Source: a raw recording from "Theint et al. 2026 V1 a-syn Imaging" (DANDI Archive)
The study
Thy1-jRGECO1a mice were injected in primary visual cortex (V1) with alpha-synuclein pre-formed fibrils, which seed aggregates like those of Lewy body dementias, or with a control solution, and imaged awake through a cranial window over the following months. The file does not say which injection this mouse received.

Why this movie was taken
The collection samples spontaneous and visually evoked activity; this is a drifting-grating session 4 months after injection. Awake, head-fixed mouse, upper layers of V1, two-photon imaging of jRGECO1a, a red calcium indicator that brightens when neurons and their processes fire; it does not report aggregates. Left: fluorescence, fixed contrast. Right: same field, rise above each pixel's 30th percentile in this clip, 0% (black) to +93% (white), smoothed, dim pixels damped; faint flickering grain is photon noise and decreases are not shown. By protocol, gratings in one of 8 directions were shown to the opposite eye for 1 s with 3 s gray between; onset times and directions are not in the file. 150 frames, 0 to 59.6 s, 0.4 s apart, each averaging 4 raw frames (10 Hz). Pixels 1.1 µm. Frames rigidly aligned; motion in depth remains; bleaching uncorrected; orientation may be rotated or mirrored.

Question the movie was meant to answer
Which neurons or processes, if any, change their calcium signal during grating viewing, and when and where?

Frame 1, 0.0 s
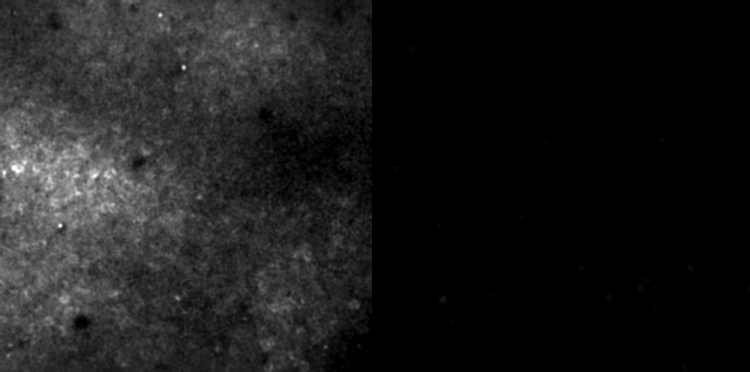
Excitatory neurons in the upper layers of this mouse's visual cortex carry jRGECO1a, which the Thy1 promoter drives mainly in pyramidal cells. When such a neuron spikes, voltage-gated channels admit calcium, the sensor binds it and brightens within tens of milliseconds, then fades once calcium is pumped out; in the visual cortex of anesthetized Thy1-jRGECO1a mice its half-decay is 110–180 ms (PMC6181368), so a signal lasting a second or more suggests continued firing. Somata report their own firing, while the fine-grained neuropil between them pools signal from many dendrites and axons. In healthy V1, a drifting grating drives sparse sets of cells tuned to its direction, and running or arousal changes their gain. The session asks who responds four months after injection, when seeded synuclein could have altered excitability or synapses, though this animal's treatment is unknown.

At the start the network is near its resting level: almost no cell rises above baseline, and only one soma-sized spot, beside a paler cell body in the lower part of the field, is faintly elevated, perhaps the tail of an earlier transient. Resting fluorescence shows dense neuropil with a few pale somata. The round dark gaps are probably blood vessels, and the broad dim region probably lies in a surface vessel's shadow, so activity there would be under-detected. The steady, tiny bright puncta may be sensor or lipofuscin in lysosomes rather than firing.

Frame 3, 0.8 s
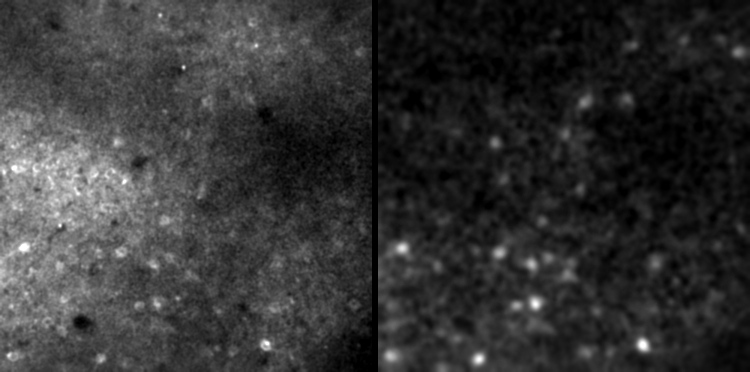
Sparse pyramidal neurons now fire within a few hundred milliseconds of each other, and the active set changes as it grows. At 0.4 s a soma near the vessel beside the bright neuropil and several cells in the lower field rise. By 0.8 s the near-vessel cell has dimmed while many other somata brighten, most strongly in the lower field. In one adjacent pair, one cell holds its level while its neighbour climbs from faint to much brighter, so each is following its own spiking.

The ring shape of several active somata fits sensor that fills cytoplasm but spares the nucleus. The neuropil rises weakly too, perhaps from pooled synaptic and dendritic activity. A grating could recruit such scattered cells, but so could arousal or spontaneous activity. A depth shift probably contributes, since new cell outlines appear and a steady punctum fades, so the near-blank first frame may not be true network rest.

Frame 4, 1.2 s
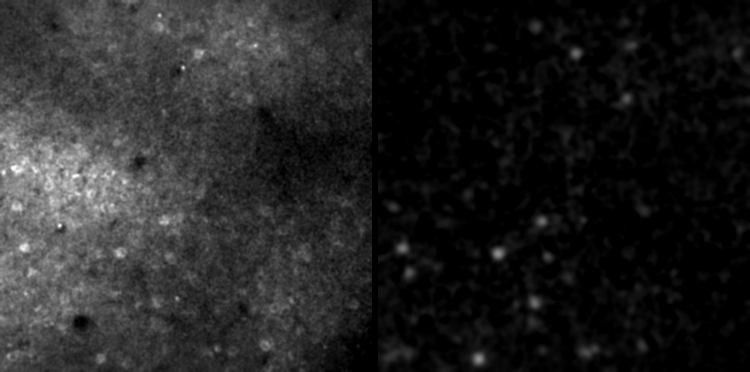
The burst of firing is now subsiding, and the active set is changing rather than fading evenly. The adjacent pair in the lower field both fall, the weaker one to near baseline, and the bright soma near the lower edge almost loses its signal. Calcium extrusion and sensor unbinding after spiking stops would produce such a decline. Two cells, one in the mid-lower field and one at the lower edge, stay bright, probably because they are still firing or fired later. A few others rise, including a soma just above the first of these and two in the upper field that were not evident before.

The weak neuropil rise also disappears, which fits less pooled dendritic and axonal activity. A near-complete drop within 0.4 s is steep but not out of reach for this sensor, whose half-decay is 110–180 ms in this kind of mouse (PMC6181368). Some cell outlines vanish while others and a dark vessel profile emerge, however, so depth motion probably accounts for part of this turnover, and a grating response cannot be assigned yet.

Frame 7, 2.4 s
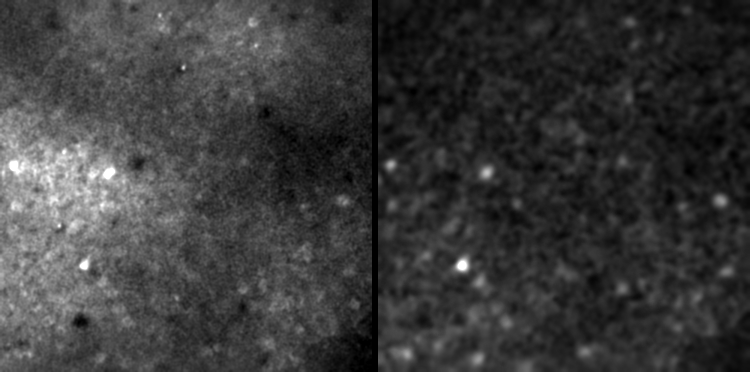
A second, different set of pyramidal neurons now fires, and the surrounding neuropil rises with them. The earlier lower-field cells fade by 1.6 s while a ring-shaped soma near the upper edge starts to brighten, peaking at 2.0 s and falling most of the way back by 2.4 s, a pace this fast sensor can follow. In that last step, a lower-field soma goes from no clear signal to the strongest in the field, joined by two somata in the bright neuropil and one beyond the vessel shadow. Rises this abrupt and confined to single cells probably reflect short bursts of spikes.

The neuropil begins to lift at 2.0 s and is higher across most of the field by 2.4 s, about 15% above its baseline, as expected if many dendrites and axons share rising input. Grating onset could do this, but so could an arousal change. Depth motion remains a rival, because other cell outlines also change.

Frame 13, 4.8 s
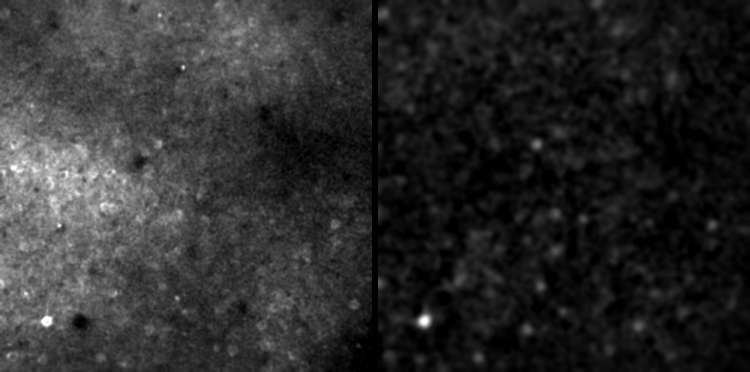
The neurons go from a shared rise to scattered, brief firing in single cells, with little lasting recruitment. By 2.8 s the strongest lower-field soma is fading as its close neighbour climbs to a similar level. At 3.2 s both are faint, and two adjacent somata in the bright neuropil are lit together. The first lower-field soma returns at 3.6 s, other lower-field cells take over at 4.0 and 4.4 s, and by 4.8 s a previously quiet soma beside the round vessel dominates, probably after a spike burst.

The neuropil rise wanes after 2.8 s and is low by 3.6 s, then lifts again, more weakly, at 4.0 s, and by 4.8 s is fading once more. The three rises so far, at 0.8, 2.4 and 4.0 s, lie about 1.6 s apart, so with onsets every 4 s they cannot all be onset responses; an offset response, arousal or spontaneous activity must explain some. The dip and return around 3.6 s could mean renewed firing, or a brief depth shift, since other cell outlines change too.

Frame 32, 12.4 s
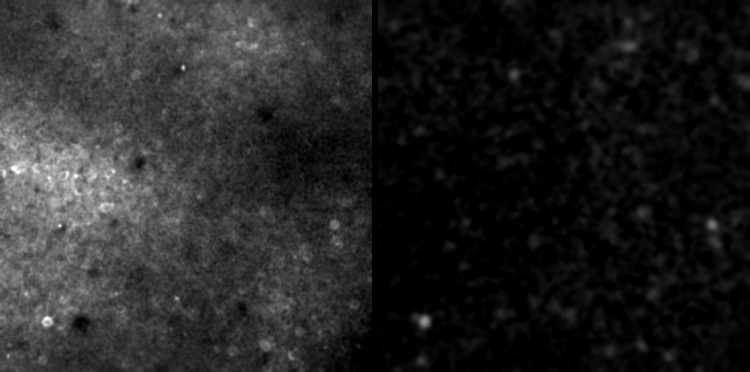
The cortex passes through a broad volley of firing, then sparse activity, then a second, differently composed group, and finally a near-silence. The volley peaks at 5.6 s, when neuropil is about 15% above baseline and two somata in the bright neuropil and a pair beyond the vessel shadow are strongest. About ten scattered somata are still bright at 6.0 s, while the vessel-side soma has fallen from its peak. Most of that set is gone by 7.2 s, when a different soma near the lower edge dominates. A weaker neuropil lift at 8.0 s comes with four or five bright cells. At 10.0 s the neuropil is diffusely raised with few bright somata, so pooled input can rise without strong local spiking. By 11.2 s it has dropped, while a loose band of somata in and below the bright neuropil is active, plus one lower-edge cell.

The two largest rises, near 5.6–6.0 and 10.0 s, fit a roughly 4 s grating cycle, but the lift at 8.0 s falls between them. A soma beyond the vessel shadow fires strongly at both and only weakly at 12.4 s, so it may follow the cycle, though onsets are unknown. Almost every signal drops out at 11.6 s. By 12.4 s the network is still quiet apart from that cell and the vessel-side soma, again moderately elevated; sharper vessel profiles suggest a depth shift may add to this quiet.

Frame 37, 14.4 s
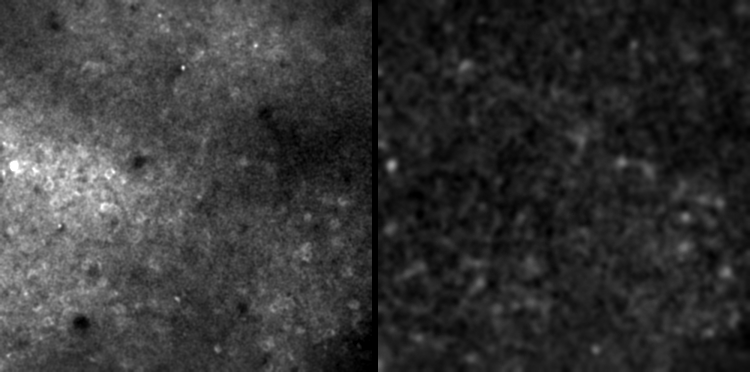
Single pyramidal neurons fire in turn over a quiet network, then a weak, widespread rise follows. The vessel-side soma fades by 12.8 s while the lower cell of the pair beyond the vessel shadow overtakes its neighbour. At 13.2 s a ring-shaped lower-field soma jumps to the strongest signal here, with little neuropil change, so it probably fired its own spike burst. By 13.6 s it has largely faded, and at 14.0 s a different soma above it and one farther along the lower field take over.

At 14.4 s the neuropil is raised across most of the field, with only modest somatic signals apart from a bright cell in the bright neuropil. This resembles 10.0 s and extends the roughly 4 s spacing, which fits grating-driven input without proving it. However, the vessel-side soma's outline is lost, new outlines appear and vessel profiles lengthen, so a depth shift probably contributes. The thin elevated strand beside the vessel shadow could be an active dendrite or structure moved into focus.

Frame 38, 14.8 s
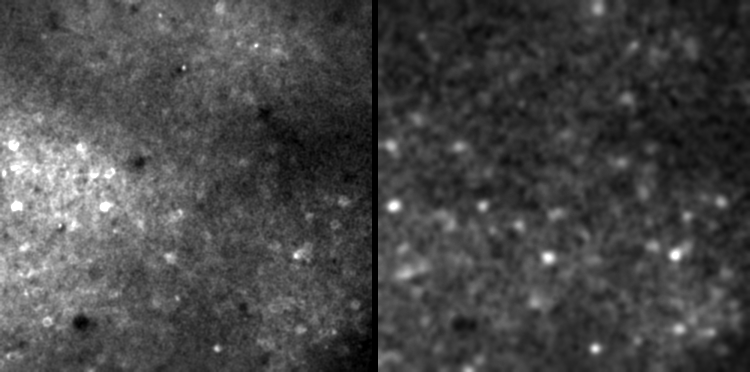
The network now enters another broad volley: many scattered pyramidal neurons rise together over neuropil that climbs across most of the field. The strongest are one soma in the bright neuropil, one in the mid-lower field and one in the lower field beyond the vessel shadow, with a lower-edge soma also bright. All were faint or only modestly elevated 0.4 s ago, so they probably fired short spike bursts on shared input that also activated the surrounding dendrites and axons. The neuropil had been climbing since 14.0 s and was already about 12% above baseline at 14.4 s; it now reaches about 22%, its highest so far, so the pooled signal led the somatic recruitment. The peak follows the broad 10.0 s rise by 4–5 s. That loosely suits the grating cycle, but an arousal change remains possible.

Depth motion contributes too: the bright-neuropil cell prominent at 14.4 s disappears, the thin strand beside the vessel shadow fades, and several cell outlines are replaced. Some newly bright somata may therefore have moved into focus.

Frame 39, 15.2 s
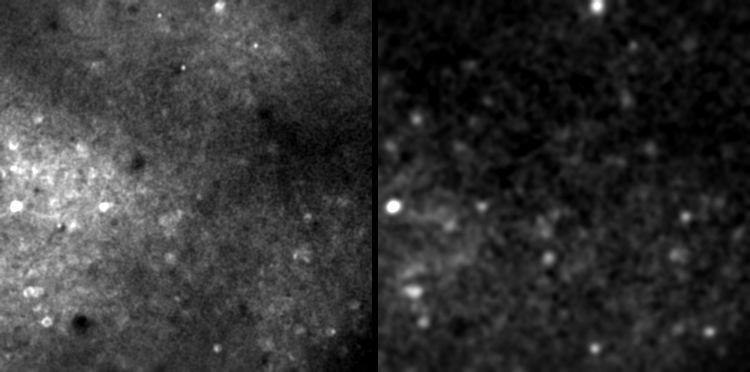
The broad volley collapses within 0.4 s, leaving a smaller group of pyramidal neurons active. The mid-lower soma drops to a moderate level, and the bright cell beyond the vessel shadow falls until it is about as faint as its neighbour. Neuropil falls with them across most of the field, from about 22% to 9% above baseline, as expected if shared input ended and calcium was cleared, but stays somewhat raised in and below the bright neuropil.

The decline is selective. The strongest bright-neuropil soma holds its signal, probably through continued spiking, while an upper-edge soma climbs from weak to very bright and an adjacent pair below the bright neuropil also rises. In the far lower field, one cell fades as its neighbour strengthens. This could reflect different response timing or tuning, though no onset is known.

Losing rather more than half its height in 0.4 s is a pace this sensor can follow, so the end of shared input could explain it. Vessel and cell outlines shift as well, so a depth change may exaggerate both the volley and its end.

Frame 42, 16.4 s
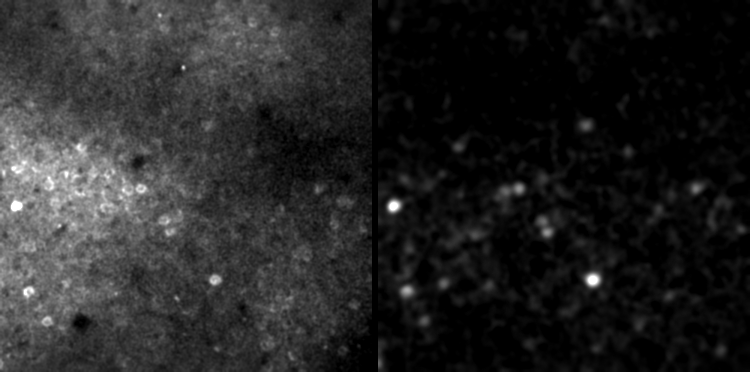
The shared volley has given way to staggered firing in individual pyramidal neurons. The vessel-side soma jumps at 15.6 s, is still bright at 16.0 s and is nearly back to its earlier level by 16.4 s. Its ring outline stays visible throughout, and the fade takes most of a second, so this is probably a real spike burst followed by calcium clearance. An adjacent pair in the mid-field also rises at 15.6 s, the lower cell first and more strongly, and both weaken by 16.4 s. A lower-field soma then appears at 16.0 s and is the brightest there by 16.4 s, while the strongest bright-neuropil soma has stayed high throughout, probably from repeated spiking.

The neuropil keeps falling, so shared input has probably waned. The spread of timing fits late or spontaneous firing more than one common grating response. The upper-edge soma's abrupt loss, and rings sharpening across the bright neuropil, suggest that depth motion adds to other changes.

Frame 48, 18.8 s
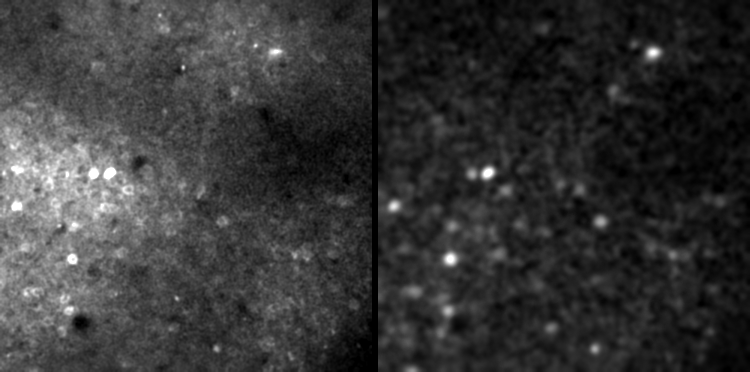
Pyramidal neurons keep firing in small, changing groups, and a new set becomes active by 18.8 s. At 16.8 s the vessel-side soma flares again, along with upper-field cells and one near the lower edge. By 17.2 s one of those upper cells dominates over raised neuropil, while the lower-field soma fades, as expected once its spiking stops. This diffuse rise comes about 2.4 s after the 14.8 s volley, so both cannot be onset responses to gratings 4 s apart; arousal or spontaneous input could drive it.

Neuropil is low by 18.0 s. A soma below the bright neuropil brightens at 18.4 s and strengthens further at 18.8 s, when two adjacent bright-neuropil cells and an upper-field cell jump, probably from spike bursts. The accompanying modest neuropil lift is 4.0 s after the volley, suiting the grating cycle. However, the persistent bright-neuropil soma nearly vanishes at 18.0 s and returns by 18.4 s as other outlines change, so depth motion probably contributes.

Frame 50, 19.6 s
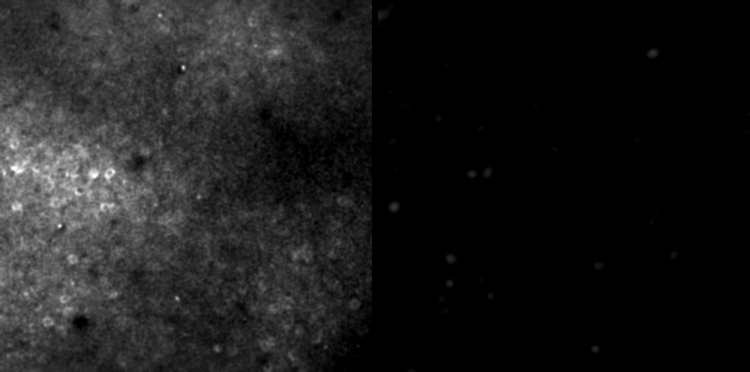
The small firing group winds down, and the network then appears almost silent. At 19.2 s the upper-field cell and the adjacent bright-neuropil pair dim modestly, while the soma below the bright neuropil stays strong and two cells beyond the vessel shadow brighten slightly. Neuropil has already fallen, so the shared lift at 18.8 s was brief, and the somata outlast it, probably through a few further spikes.

By 19.6 s nearly all signal is gone, and the field as a whole sits about 10% below its usual baseline. The faint spots that remain mostly mark cells active moments earlier, as residual calcium would, and the bright-neuropil pair and the soma below them now show rings at their earlier positions, so much of the decline is probably real. A loss this complete within 0.4 s needs spiking to have stopped almost everywhere at once; that is possible with a sensor this fast, but puncta and rings are also exchanged, so a depth shift probably exaggerates the silence.

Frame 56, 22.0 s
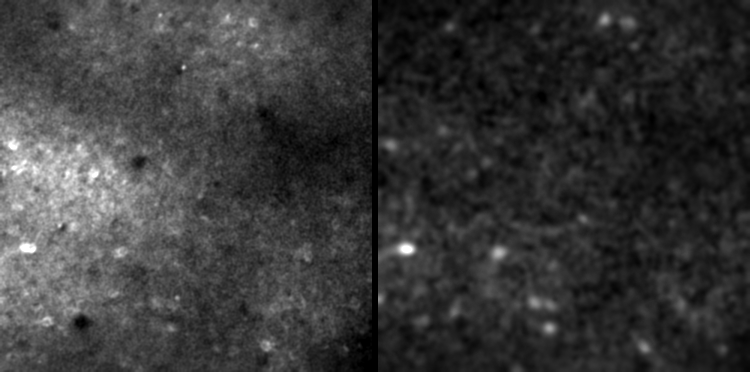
The network stays quiet for about 1.6 s while a few pyramidal neurons fire alone, then shifts into a new shared rise. At 20.0 s a soma at the lower margin of the bright neuropil jumps from faint to strongest; it is the same cell that stayed lit from 14.8 s through the last volley. A weaker cell above the round vessel rises too. A mid-lower soma follows at 20.4 s and is nearly gone by 21.2 s. The first cell stays high through 20.4 s, then fades in place over more than a second, slower than this sensor's own decay, so it probably keeps firing at a falling rate. Neuropil stays low meanwhile, so a few cells can fire without much pooled input.

By 21.6 s several different somata lift weakly, and at 22.0 s neuropil rises across most of the field. One lower-field soma, faint just before, becomes strongest, and two upper-field cells brighten. This rise begins 3.2 s after the one at 18.8 s, loosely compatible with a grating but also with arousal. Bright-neuropil rings blur and a punctum disappears, so a depth shift probably enlarges it.

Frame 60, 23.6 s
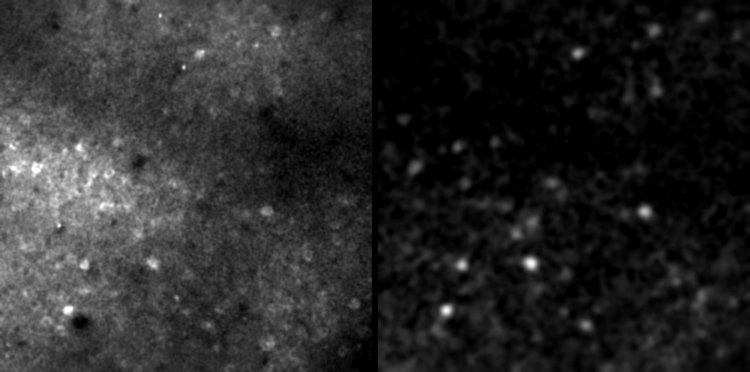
Shared input continues, and pyramidal neurons join it one after another before the active set turns over. As neuropil stays raised at 22.4 s, one upper bright-neuropil soma and one beside the lower round vessel jump to the strongest level, alongside the left-lower cell. At 22.8 s a second bright-neuropil soma peaks and a cell below it strengthens. These staggered rises probably reflect different response latencies or spike bursts.

Neuropil falls by 23.2 s, while the first bright-neuropil soma fades in place until 23.6 s, as calcium clearance predicts. By then other lower-field cells dominate, including a different neighbour of the round vessel, with new activity below the vessel shadow and in the upper field, so local firing outlasts the shared rise.

Measured near its height, this volley follows 18.8 s by 3.6–4.0 s, fitting the grating cycle better than its start suggested, though onset remains unknown. The left-lower soma's abrupt loss and simultaneous exchanges between neighbouring cells suggest a depth shift exaggerates the turnover.

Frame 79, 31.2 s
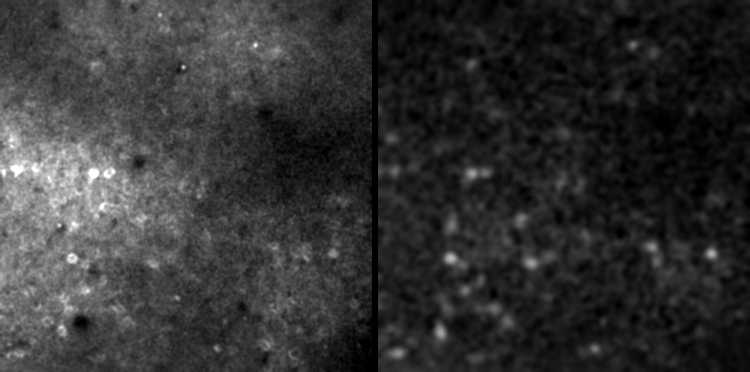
The network winds down from the previous volley, shares one more weak rise, falls into its deepest quiet so far, then recruits a new group of pyramidal neurons. At 24.8 s the leading lower-field somata are still lit in place but dimmer, probably from waning spiking, while a lower-edge cell takes over. Almost nothing is elevated at 25.6 s.

Neuropil then lifts across the field at 26.4–26.8 s, about 8% above baseline and 4.0 s after the last volley's height, with only a few moderately bright somata, one in the mid-field and one below the bright neuropil among them. So shared input does return on the cycle, but drives little strong firing.

From 27.6 to 28.4 s the whole field falls about 15% below its usual baseline. A single small lower-field soma, weakly visible since 26.0 s, fires strongly at 29.2 s as neuropil lifts again. Neuropil is diffusely raised at 30.4 s, 4.0 s after the previous rise, with few bright somata; the adjacent bright-neuropil pair joins at 30.8 s and many lower-field cells by 31.2 s, as if shared input preceded local spiking.

This regular spacing fits the grating cycle, though arousal could still set the size of each rise. Changed puncta at 31.2 s suggest that a depth shift adds to the recruitment.

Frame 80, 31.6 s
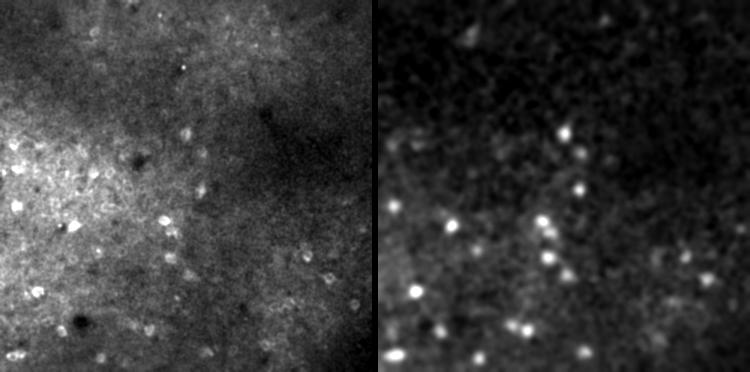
The volley becomes more strongly somatic: more than a dozen pyramidal neurons are now bright, and most were faint or unseen 0.4 s earlier. They include a loose chain running down the mid-field from the edge of the vessel shadow, plus cells below the bright neuropil and along the lower edge. Several are familiar: the adjacent mid-field pair, the soma just below them and the soma at the lower margin of the bright neuropil also led the firing near 15–16 s. An ensemble is probably being reactivated, by a similar stimulus or by internal state. Neuropil does not rise everywhere to match; it is raised in the lower field and falls in the upper field. If the somatic rises are real, they probably reflect local spike bursts following the shared input that peaked at 30.4 s.

The best evidence comes from cells that keep their place: a soma below the bright neuropil and one at the lower edge both strengthen at their earlier positions, while the soma beside the lower round vessel stays about level.

The bright-neuropil pair and a strong lower-field ring, however, are nearly lost. With a punctum fading and many cell outlines exchanged, a depth shift probably contributes to the recruitment.

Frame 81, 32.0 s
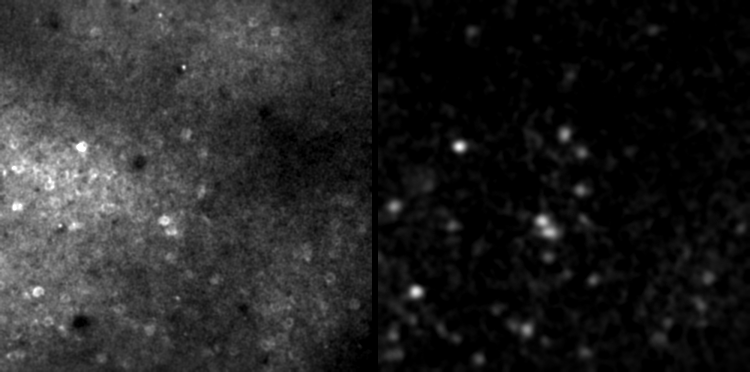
The volley is ending: shared input has probably waned, and most of the recruited pyramidal neurons are clearing calcium while a few remain strongly active. Neuropil falls to near baseline across the field, and the mid-field chain dims in place. Its members decline unevenly: in the adjacent pair the upper cell weakens while the lower one roughly holds, and the soma just below them loses most of its signal. A soma above the lower round vessel stays nearly as bright, probably from continued spiking. One bright-neuropil soma, not evident 0.4 s earlier, jumps to among the strongest, so local firing again outlasts the shared rise. It also lit up near 16 s with the same pair, another sign that this group fires together.

Because the chain persists at the same positions, much of its recruitment is probably real. The soma below the bright neuropil and the lower-edge cell collapse within 0.4 s, steeper than most cells here, and vessel profiles and rings sharpen, so a depth shift may add to the fall and to the new soma's appearance.

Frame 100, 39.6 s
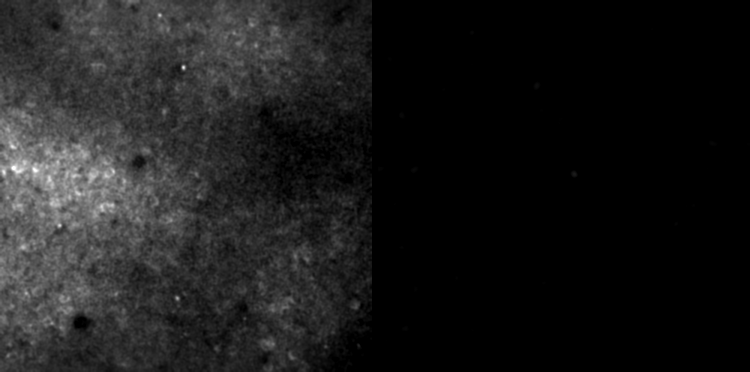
The recruited group drops out, and the network alternates between weak shared rises and near-silence. At 32.8 s neuropil lifts briefly while a soma farther down the lower field, the one that dominated near 16.4 s, becomes very bright. At 33.2 s the upper cell of the mid-field pair is still bright, the lower has nearly gone and the soma just below is lit, so some pyramidal neurons probably fire again after the shared volley. All four are quiet by 34.4 s, leaving a few cells toward the far lower field.

Neuropil rises again at 34.8 s, 4.0 s after the preceding volley, then the field falls about 10% below baseline at 35.6–36.0 s, while many rings keep their positions, so that quiet is probably mostly real. A lift at 36.8 s is confined to the upper field; the one at 38.8 s, 4.0 s after 34.8 s, includes the lower field. Each recruits few strong somata: one beyond the vessel shadow at 37.2 s, another below the bright neuropil at 38.4–38.8 s. Weaker grating responses, lower arousal or adaptation could explain this.

By 39.6 s almost nothing is elevated, again 4.0 s after the previous silence began. Familiar rings blur or vanish, so a depth shift may exaggerate it, but the regular return suggests the quiet belongs to the cycle.

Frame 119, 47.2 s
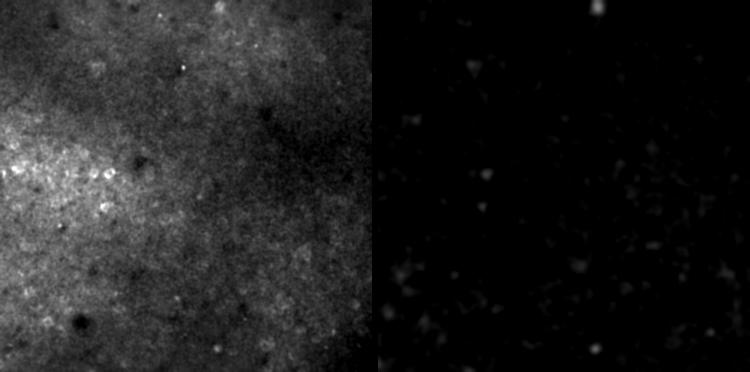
Shared input returns to the network and builds before strong somatic firing, as it did near 30 s. Neuropil starts to lift at 41.2 s, is still weak at 42.0 s with few bright somata, and is highest at 42.8 s, 4.0 s after the 38.8 s rise. By then a scattered group of pyramidal neurons has joined, led by one above the lower round vessel, and the adjacent bright-neuropil pair is still bright at 43.2 s. Rings mark that pair's positions at 40.8 and 46.0 s too, so its rise is probably a real spike burst rather than cells moving into focus.

Nearly all of this set is down by 43.6 s and the field stays low through 44.4 s, so spiking probably stopped almost together. Neuropil rises again from 45.2 to 46.4 s, but with only one or two strong somata, so similar pooled input can recruit very different numbers of cells, perhaps through tuning or arousal. At 46.4–46.8 s one member of the bright-neuropil pair leads. The rises at 38.8, 42.8 and 46.4–46.8 s recur about every 4 s, as a grating cycle would.

By 47.2 s the neuropil is quiet and an upper-edge soma dominates. The blurred round vessel and faded puncta suggest that a depth shift contributes.

